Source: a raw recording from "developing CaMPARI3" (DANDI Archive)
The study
CaMPARI is a fluorescent calcium sensor that violet light converts permanently from green to red while calcium is high. Its fluorescence also dims reversibly when it binds calcium, the opposite sign to GCaMP. To develop CaMPARI3, the authors expressed CaMPARI1 and candidate variants in mice and compared them by two-photon imaging of visual cortex.

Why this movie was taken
It is one of many recordings in that comparison, here of the original sensor, CaMPARI1, delivered by local AAV injection (mouse C10, P60, sex not recorded). Primary visual cortex, 120 µm deep by the recording's name, 950 nm excitation, recorded after photoconversion; whether stimuli were shown is not stored. Left: fluorescence (darker when calcium rises). Right: same area, fall below each pixel's 85th percentile in this clip, in noise units (1 black, 30 white), so dimming appears white. 150 frames over 39.73 s (about 0.27 s apart), each averaging 8 raw frames; raw frames 1551-2750 of 9640, chosen using the authors' traces, not at random. Central 492x492 of 512x512 px; no scale. Smoothed in time (0.40 s) and space; no motion or bleaching correction. Mottle is noise; tissue movement, bleaching, stray light or vessel shadows can also show on the right.

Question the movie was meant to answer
Does CaMPARI1 fluorescence change over time in this field, and if so where, when and for how long?

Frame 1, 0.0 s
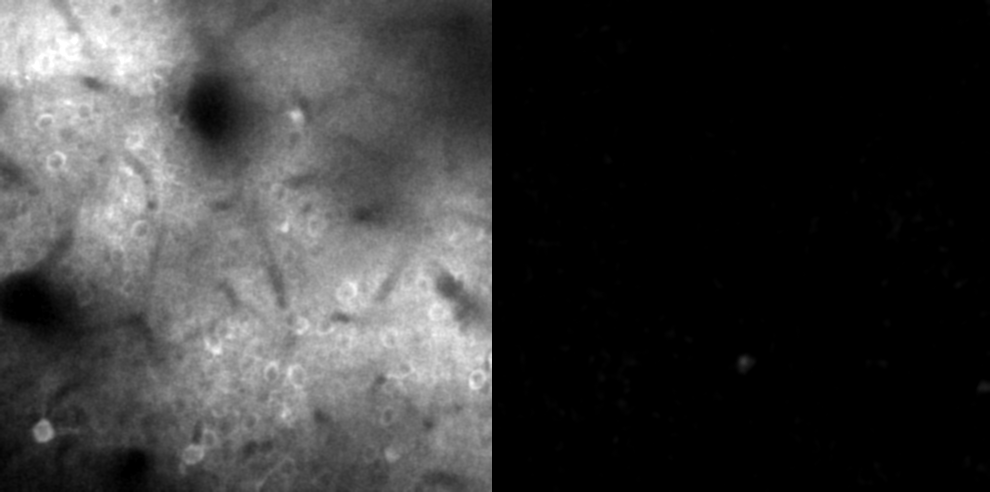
These are neurons of upper visual cortex, probably superficial layer 2/3 at this depth, carrying CaMPARI1 in their cytoplasm. Many cell bodies appear as rings because the sensor is largely kept out of the nucleus, while the haze between them is neuropil, the mesh of dendrites and axons. Blood vessels contain no sensor, so capillaries run through as dark streaks and the large dark patches are probably bigger vessels or their shadows.

When a neuron fires, voltage-gated channels admit calcium. Calmodulin in the sensor binds it and grips its partner peptide, which in CaMPARI dims the fluorophore; pumps and exchangers then clear the calcium and fluorescence recovers. The recording asks which cells dim, when and for how long, using this reversible response rather than the permanent photoconversion already done.

At the start, the population is mostly quiet: nearly all somata and neuropil sit close to their own bright baseline. One soma-sized spot among the lower central cells is weakly dimmed, and a fainter one lies beside a ring-shaped cell at the lateral edge. Both could be neurons with modestly raised calcium, perhaps the tail of earlier firing, but a single frame cannot separate rise from recovery, or exclude slight tissue movement.

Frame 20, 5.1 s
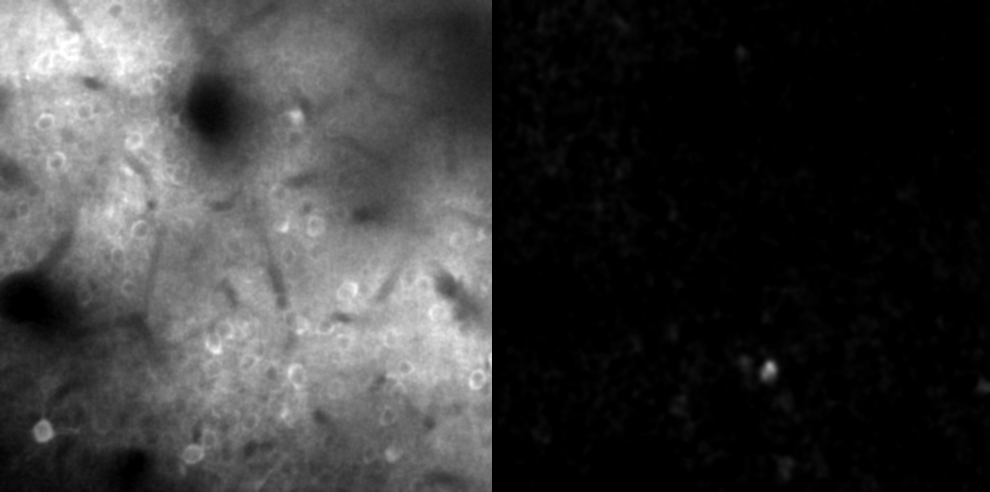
A second neuron has probably just fired a burst: a ring-shaped cell beside the spot noted at the start dimmed sharply between 4.3 and 5.1 s, and its ring has faded in the fluorescence view while the ring of its other close neighbour persists. Calcium entering through voltage-gated channels during a few closely spaced spikes could load the sensor this quickly. Only one of two adjacent cells responding fits the sparse firing known from layer 2/3.

The first spot weakened over about 1.6 s but never cleared, strengthened again by 4.3 s, and has eased only slightly since. A decaying tail alone therefore no longer explains it; repeated weak firing is possible. The spot at the lateral edge persisted, peaked near 3.7 s and then weakened. It lies over a sensor-poor gap beside the ring-shaped cell, whose own far wall stays constant, so a small vessel or a second cell cut off by the field edge is as likely as that neuron.

Faint dimming now begins across much of the tissue. Weak neuropil calcium or blood-related shading could cause this. The tissue has not shifted measurably and inactive cells keep their sharpness, so movement does not explain the strong response.

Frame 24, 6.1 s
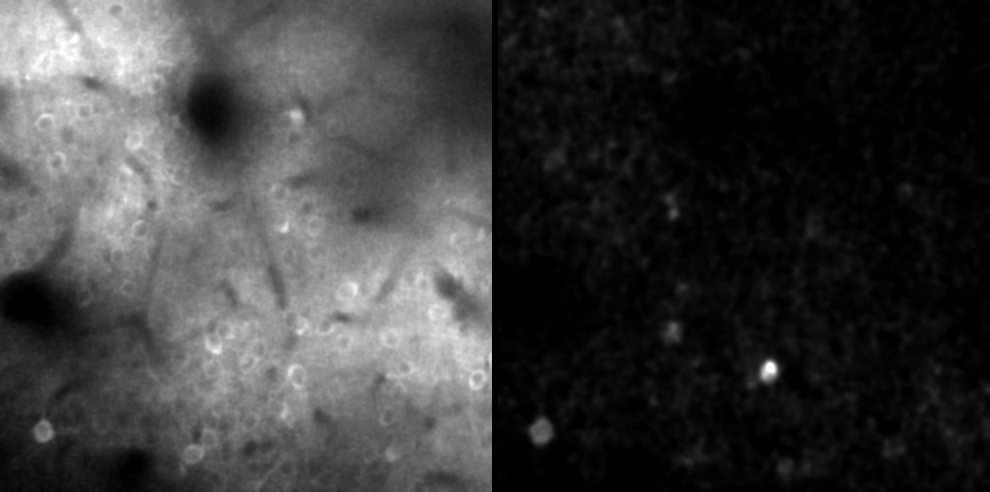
A second well-labelled neuron has probably begun to raise its calcium: the isolated soma with a thin process, near the lower corner, starts dimming by about 5.3 s and deepens through 6.1 s. The dimming takes in the whole cell outline rather than one edge, and the surrounding tissue stays in place, which favours calcium over movement. Its gradual onset suggests continuing spikes, or slow loading of a large, heavily labelled cell.

The earlier strong responder is still dimming further, its gain slowing toward 6 s. Calcium entry is therefore probably outpacing clearance, as in sustained firing, so a single brief burst now looks too simple. Its weakly active neighbour has recovered by more than half, so the two cells do not rise and fall together.

A soma-sized patch between these two neurons and a pair of smaller spots above it also strengthen, and a ring-shaped cell right of centre, two cells near the lower margin and a ring-shaped cell beside the large dark vessel start to dim faintly. Several neurons are thus probably being recruited within about a second. Diffuse dimming grows across the tissue to about 4%, as neuropil activity or blood-related shading could produce.

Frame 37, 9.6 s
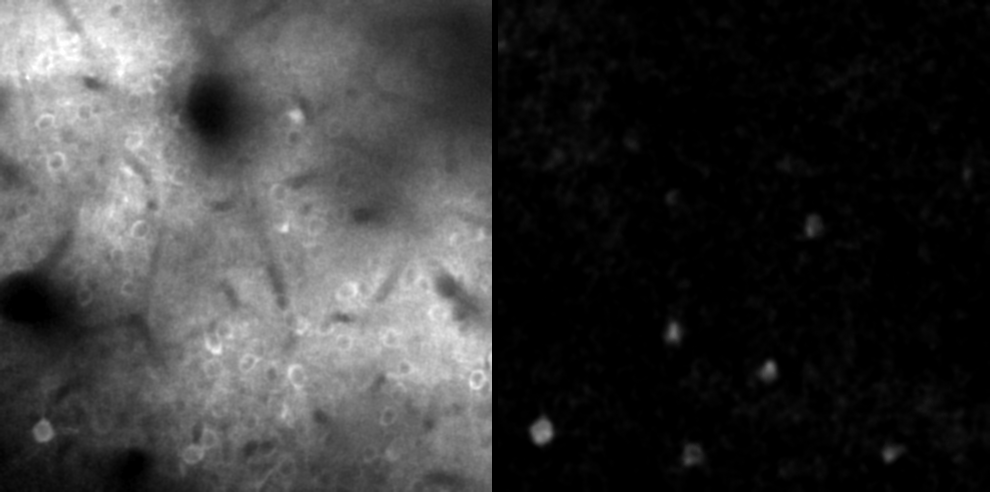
The most active neuron has probably stopped its sustained firing and is now clearing calcium. Its dimming stays strong until about 8.0 s, near 25-30% of its resting fluorescence, then falls steeply through 9.6 s without reaching baseline. Pumps and exchangers are probably removing calcium faster than it enters, though slow release from the sensor may add to the tail.

Other cells follow different clocks. The isolated corner neuron deepens until roughly 8.0-8.5 s and is only slightly weaker at 9.6 s; its thin processes dim by about 4-5% too, so calcium probably rises in its neurites as well. The soma-sized patch between these two neurons peaks near 8 s and declines gently. A ring-shaped cell right of centre rises slowly to about 8.5-9 s, and two cells near the lower margin also become distinct. This staggered order suggests separate firing histories within a loosely shared episode.

The diffuse dimming, nearly 5% at its peak, has only about half recovered by 9.6 s. The somata dim several times more than this, while inactive rings beside them follow only the diffuse fall, so a uniform brightness change cannot explain the somatic signals.

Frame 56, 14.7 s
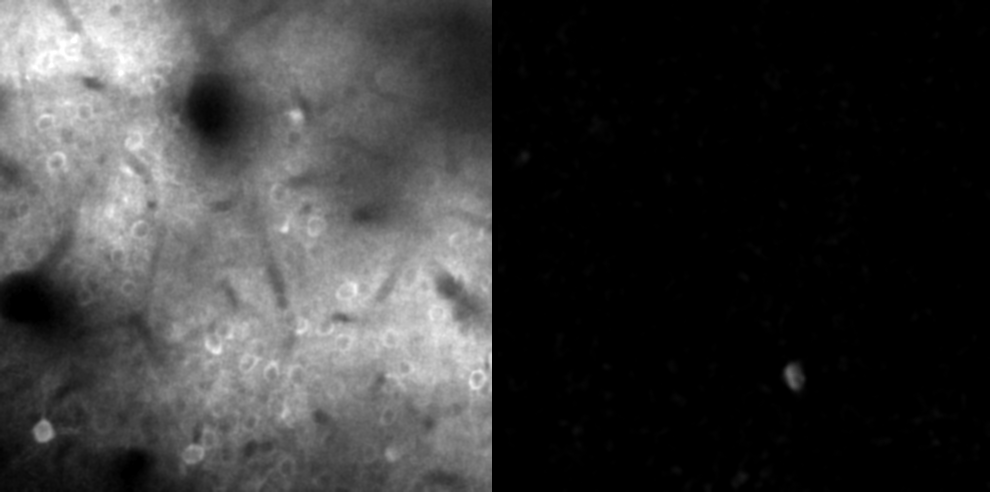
A different neuron has probably begun firing just as the previously active group has gone quiet. The ring-shaped cell directly beside the earlier strongest responder dims faintly by 13.9 s and strongly by 14.7 s, and its ring almost vanishes in the fluorescence view. Calcium entry during a burst would fit. The earlier responder's ring is now visible again, and the surrounding tissue stays near baseline and in place, so movement is a poor explanation for so local a change.

Before this, the active somata all recovered: the strongest responder was almost clear by 11.2 s, the soma-sized patch lingered slightly, and the corner neuron retained a trace until 12.3 s. Calcium extrusion and sequestration probably outpaced entry once firing slowed. The diffuse signal cleared over the same seconds, so a shared fall in network activity probably contributed and the firing histories were not wholly separate.

The rounded spot beside the lateral ring-shaped cell darkened again between about 11 and 13 s, out of step with the group. A vessel or a cell cut off by the field edge could explain it.

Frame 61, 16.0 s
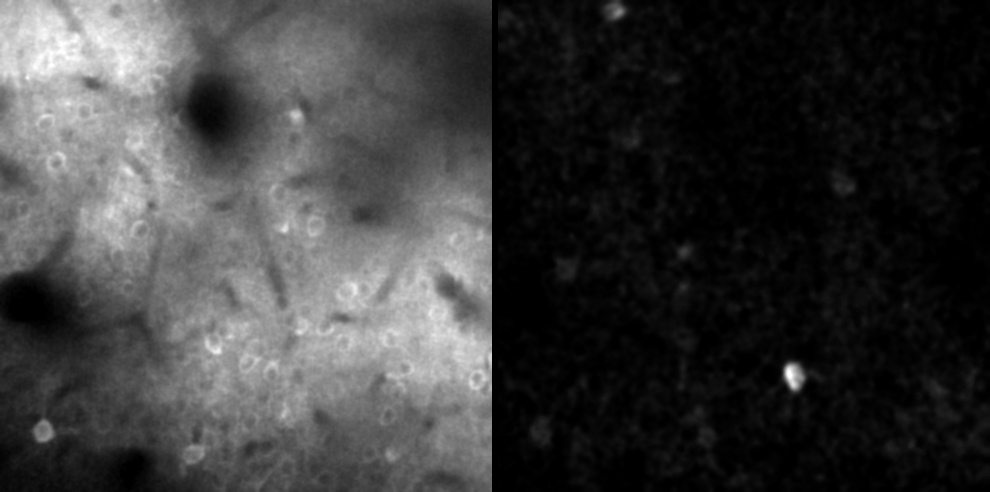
The newly active neuron is probably still firing: its dimming deepens steadily from 14.7 to about 15.5 s, then levels off through 16.0 s. Calcium entry and binding probably outpace clearance at first, then approach balance, though near-saturation of the sensor could also slow the rise. The response fills the soma, and faint streaks beside and below it may be proximal dendrites, but they barely exceed the mottle.

Another compact source at the upper margin emerges by 15.5 s and strengthens through 16.0 s. It sits on the rim of a dark, sensor-free disc that widens as the rim dims. That could be a neuron whose cytoplasm dims around an unlabelled nucleus, or a vessel seen end-on whose calibre changes, so its identity is open. Several cells dim faintly over the same second, including a ring-shaped soma above the main responder and the isolated corner neuron.

Diffuse dimming returns with them, as around 5-6 s. This recurrence supports a shared network, neuropil or blood-related component. The tissue stays in place and inactive rings keep their contrast, so focal movement is an unlikely cause of the somatic signals.

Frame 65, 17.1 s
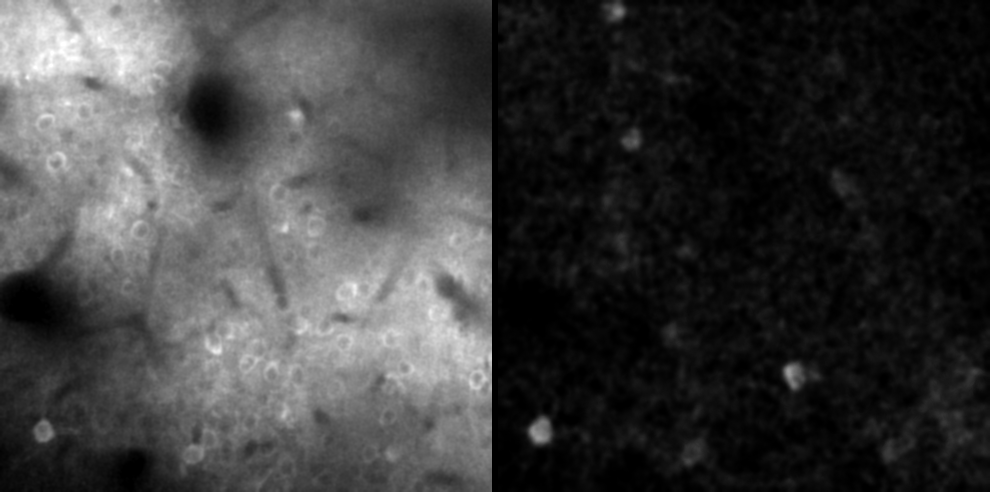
The isolated corner neuron has probably entered a second episode of firing, while the neuron that led the last burst is recovering. The corner cell's dimming climbs from faint at 16.0 s to strong at 17.1 s and again fills its whole outline, so calcium entry is probably outpacing clearance. Its rise is gradual, as in the first episode, which hints at repeated spikes or slow loading in this cell. Both episodes accompany diffuse dimming, but the soma dims several times more, so the two need not share a cause beyond their timing.

The previous leader stays strong to about 16.3 s, then loses much of its dimming by 17.1 s, probably because firing has slowed and pumps and exchangers are catching up. A single uniform change would not easily explain these opposite trends.

The ring-shaped soma beside the large dark vessel patch also strengthens, and the same two lower-margin cells that responded with the corner neuron in the first episode emerge faintly again. The upper-margin source peaks near 16.5 s and then weakens slightly as its dark disc begins to shrink. Activity is thus probably shifting between cells, with the diffuse signal still present.

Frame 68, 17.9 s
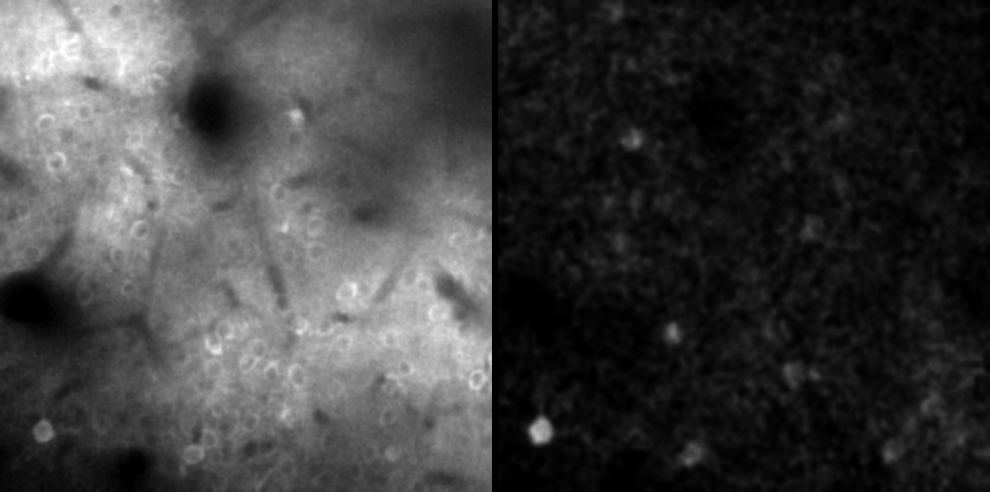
The neuron that led the last burst is probably close to finishing its calcium clearance, while the isolated corner neuron holds a high load. The former leader falls from near peak to faint in about 2 s, half of its dimming going within about 1.6 s of the peak. The first strong responder needed about 1.8 s, so the two recover at nearly the same pace; sensor release or similar clearance could set that pace, and no extra firing is needed to explain the difference.

A small spot beside the former leader persists as the soma recovers. It also dimmed during the first episode, when that soma was quiet, so it more likely belongs to another cell or process than to a dendrite of the former leader.

The corner neuron deepens slightly further across its whole outline, consistent with continued spiking. The soma-sized patch between it and the central cell cluster, active in the first episode, climbs again from faint to a distinct compact source. The ring-shaped cell right of centre also reappears from 17.6 s, while the upper-margin source fades. The same cells are thus being recruited again, and these opposite trends favour local calcium changes over uniform drift.

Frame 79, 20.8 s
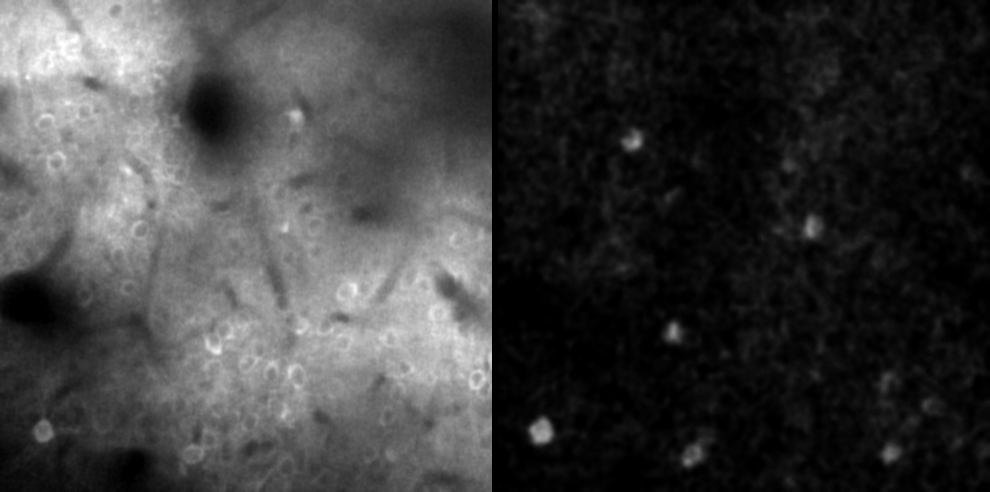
The ring-shaped neuron right of centre has probably moved from weak to sustained firing: its dimming climbs steadily from 17.9 to about 20.3 s, then levels off, as if calcium entry and clearance were approaching balance. A small cell near the lower lateral corner responds more briefly, emerging by 18.4 s, peaking around 19.2-19.7 s and fading by 20.8 s. Its dimming forms a ring, as expected if the change is in cytoplasmic sensor around a sensor-poor nucleus. A source nearby, against a capillary, emerges weakly as this one fades, and the lateral lower-margin cell strengthens.

The former leader is nearly clear by about 18.9 s. The spot beside it lasts beyond 20 s, again favouring a separate source.

The corner neuron and the compact source stay active on a plateau, the corner cell's thin processes dimming with it by about 4-5%. Diffuse dimming also holds, near 5-6%, until about 20.3 s and only begins to ease at the end, so the group and the shared component are still running together. The vessel-side cell dims progressively to 20.8 s, often as a crescent; its surroundings do not move, so uneven sensor around its nucleus is a better explanation than movement.

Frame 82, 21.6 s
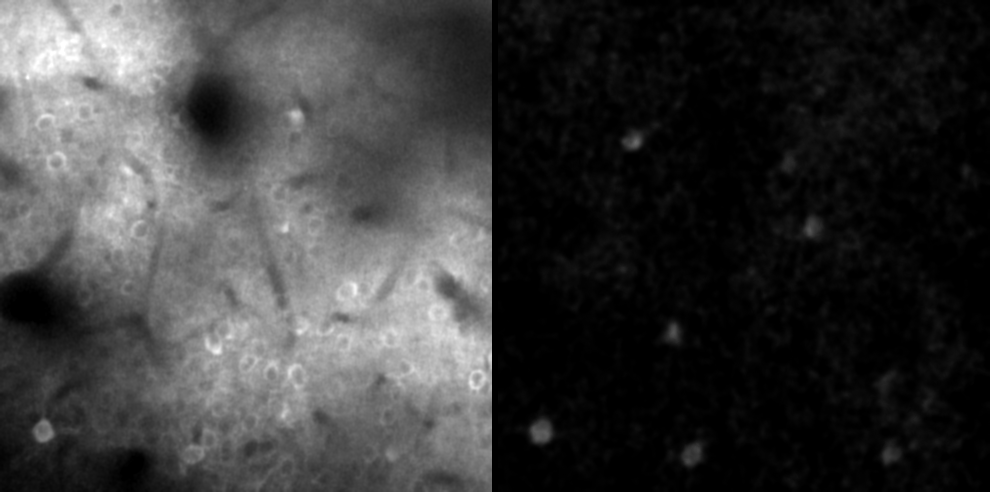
The active neurons are probably now clearing calcium together. Between 20.8 and 21.6 s the corner neuron, the compact source, the vessel-side cell and the ring-shaped cell right of centre all lose dimming steadily, though none reaches baseline. Firing has probably slowed in each, letting pumps and exchangers outpace entry. The plateau of the cell right of centre has therefore given way to recovery. The central lower-margin cell fades less, and the small lower corner cell that responded briefly is fading toward the background.

The diffuse dimming falls over the same second, as it did when the first group recovered. A drop in shared network drive would fit, but so would a general change in brightness, such as blood-related shading. The somata lose more dimming than the surrounding tissue, so an equal brightness shift everywhere is not enough. Cells that stayed quiet keep their place and contrast throughout, which makes returning focus an unlikely cause. The vessel-side cell remains lopsided but fixed in position.

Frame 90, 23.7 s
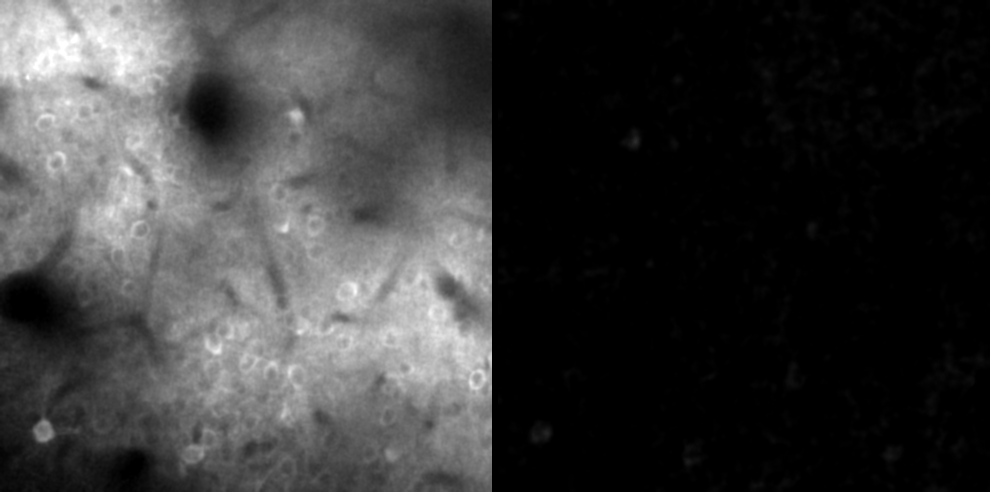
The population has probably returned close to its quiet state, with calcium clearance complete in some cells and nearly so in the rest. No new responder appears by 23.7 s, so entry through voltage-gated channels is probably low and extrusion dominates.

The cells finish at different rates. The compact source declines steadily and is almost lost by 23.5 s, whereas the ring-shaped cell right of centre falls to a faint remnant. The corner neuron, the vessel-side cell and the lateral lower-margin cell still sit about 4-5% below their earlier quiet level. The vessel-side cell is the most distinct, perhaps from residual firing or a larger calcium load.

The diffuse dimming shrinks from more than 5% to between 1 and 2%, and the ring right of centre is clear again in the fluorescence view. This second shared recovery, after the one near 11-12 s, strengthens the case for a common component. Falling network drive would fit, as would a change in blood-related shading. Quiet cells show no change in sharpness, so returning focus is not needed; the small remaining deficit could include slow bleaching.

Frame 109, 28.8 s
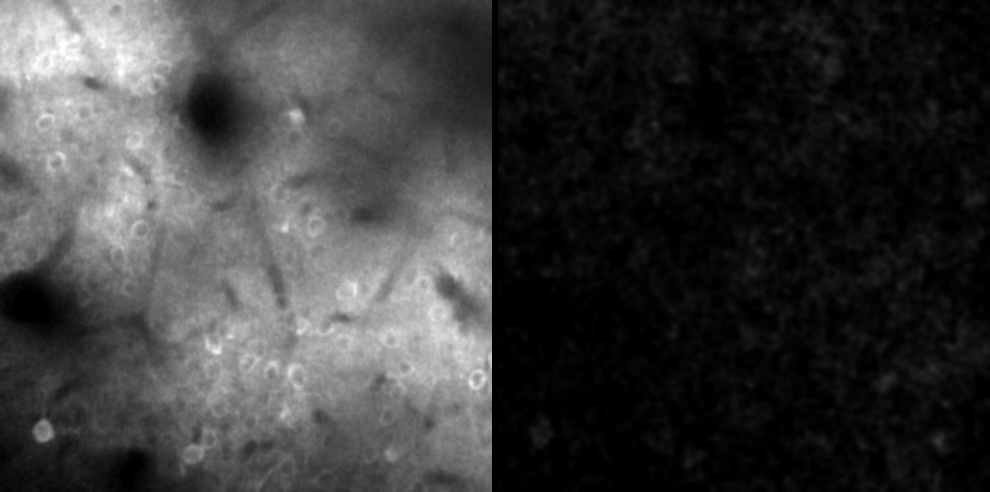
The population stays quiet until about 26 s, then a few small sources probably fire briefly. The remnants in the corner neuron and vessel-side cell linger to about 26 s, and the corner neuron's is gone by 27.7 s, so its calcium clearance is then complete. By 27.2 s, three compact spots have dimmed: one at the lateral edge, one above the lower lateral corner and a weaker one nearer that corner. The first two persist at 28.0 s, and all are weaker by 28.8 s. The strongest reaches about 10% and has lost more than half of this by 28.8 s. That is shorter than the earlier sustained responses and fits a few spikes followed by prompt extrusion. Similar timing suggests shared input. The strongest spot lies against a capillary, so a change in that vessel could mimic it.

Diffuse dimming then rises sharply between 28.0 and 28.8 s as these spots fade, and the corner neuron faintly reappears. No strong somatic response accompanies it yet. Widespread neuropil activity is possible, but blood-related shading is equally plausible; gradual bleaching alone would be too slow, and the tissue shows no focus change.

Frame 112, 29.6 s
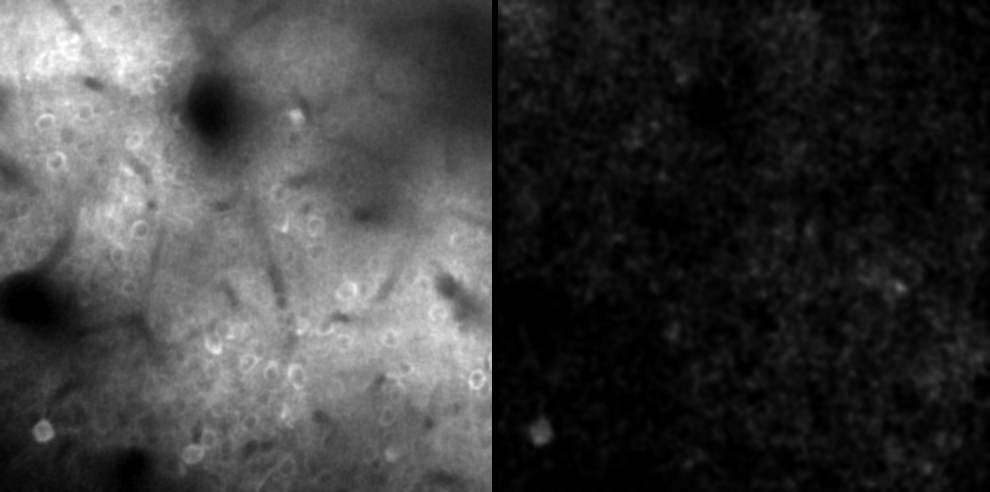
The isolated corner neuron has probably begun a third episode of firing. Its dimming climbs steadily from faint at 28.8 s to distinct at 29.6 s, again across the whole soma, so calcium entry is probably outpacing extrusion and sensor-bound calcium is building up. As in its earlier episodes, diffuse dimming rises too, and here it was already widespread before the soma became distinct.

Shared network input could drive both the neuropil and this cell. Equal fractional dimming everywhere fits poorly, because other bright somata, including the ring at the lateral edge, show no comparable response, and they keep their sharpness, so a focal shift does not explain it either.

A compact spot, smaller than most somata, appears from about 28.5-29 s beside a capillary right of centre and strengthens to about 10%. It may be a dendrite or part of a cell. The tissue next to it does not brighten in return, as a sideways shift of the vessel would require, so vessel movement is less likely, though a change in vessel calibre remains possible. The small lower lateral spots keep fading.

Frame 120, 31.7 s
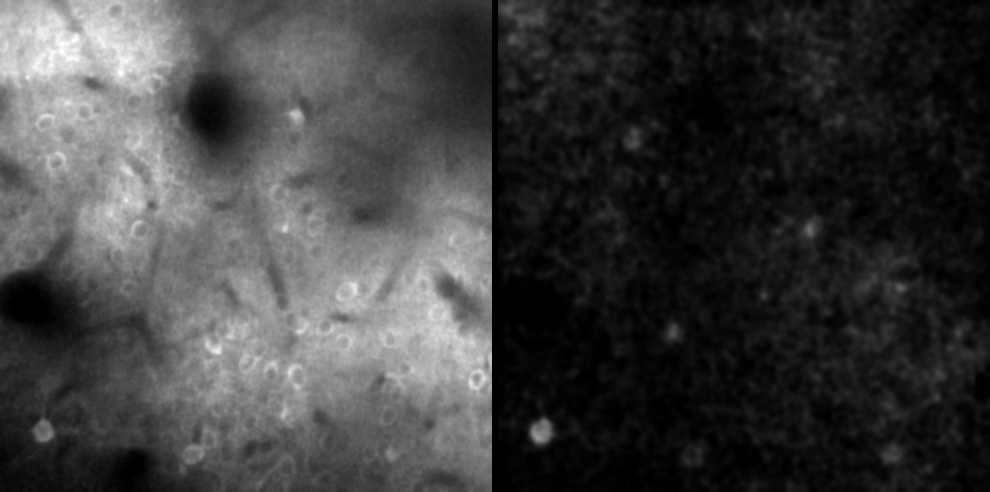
Much the same group of neurons active around 6-9 and 17-21 s has probably been recruited again, led by the isolated corner neuron. Its dimming climbs steadily across the whole soma through 31.7 s, so calcium entry is still outpacing clearance. The compact source between it and the central cluster emerges by 30.4 s and keeps strengthening slowly. A ring-shaped cell right of centre is already distinct by 30 s, pauses, and strengthens again after 30.9 s together with the vessel-side cell, and two lower-margin cells become faintly distinct by 31.5 s.

This staggered return suggests a recurring, loosely coordinated set of cells sharing input, although each probably spikes on its own schedule. Diffuse dimming persists with it, near 5%. Cells outside the group dim no more than the surrounding tissue and nothing moves or blurs, so the same cells are unlikely to be picked out by repeated focal movement.

The spot beside the capillary eases slightly after 30.9 s but remains about 9% dimmed. No matching brightening appears next to it, so a small process or part of a cell with raised calcium fits at least as well as vessel movement.

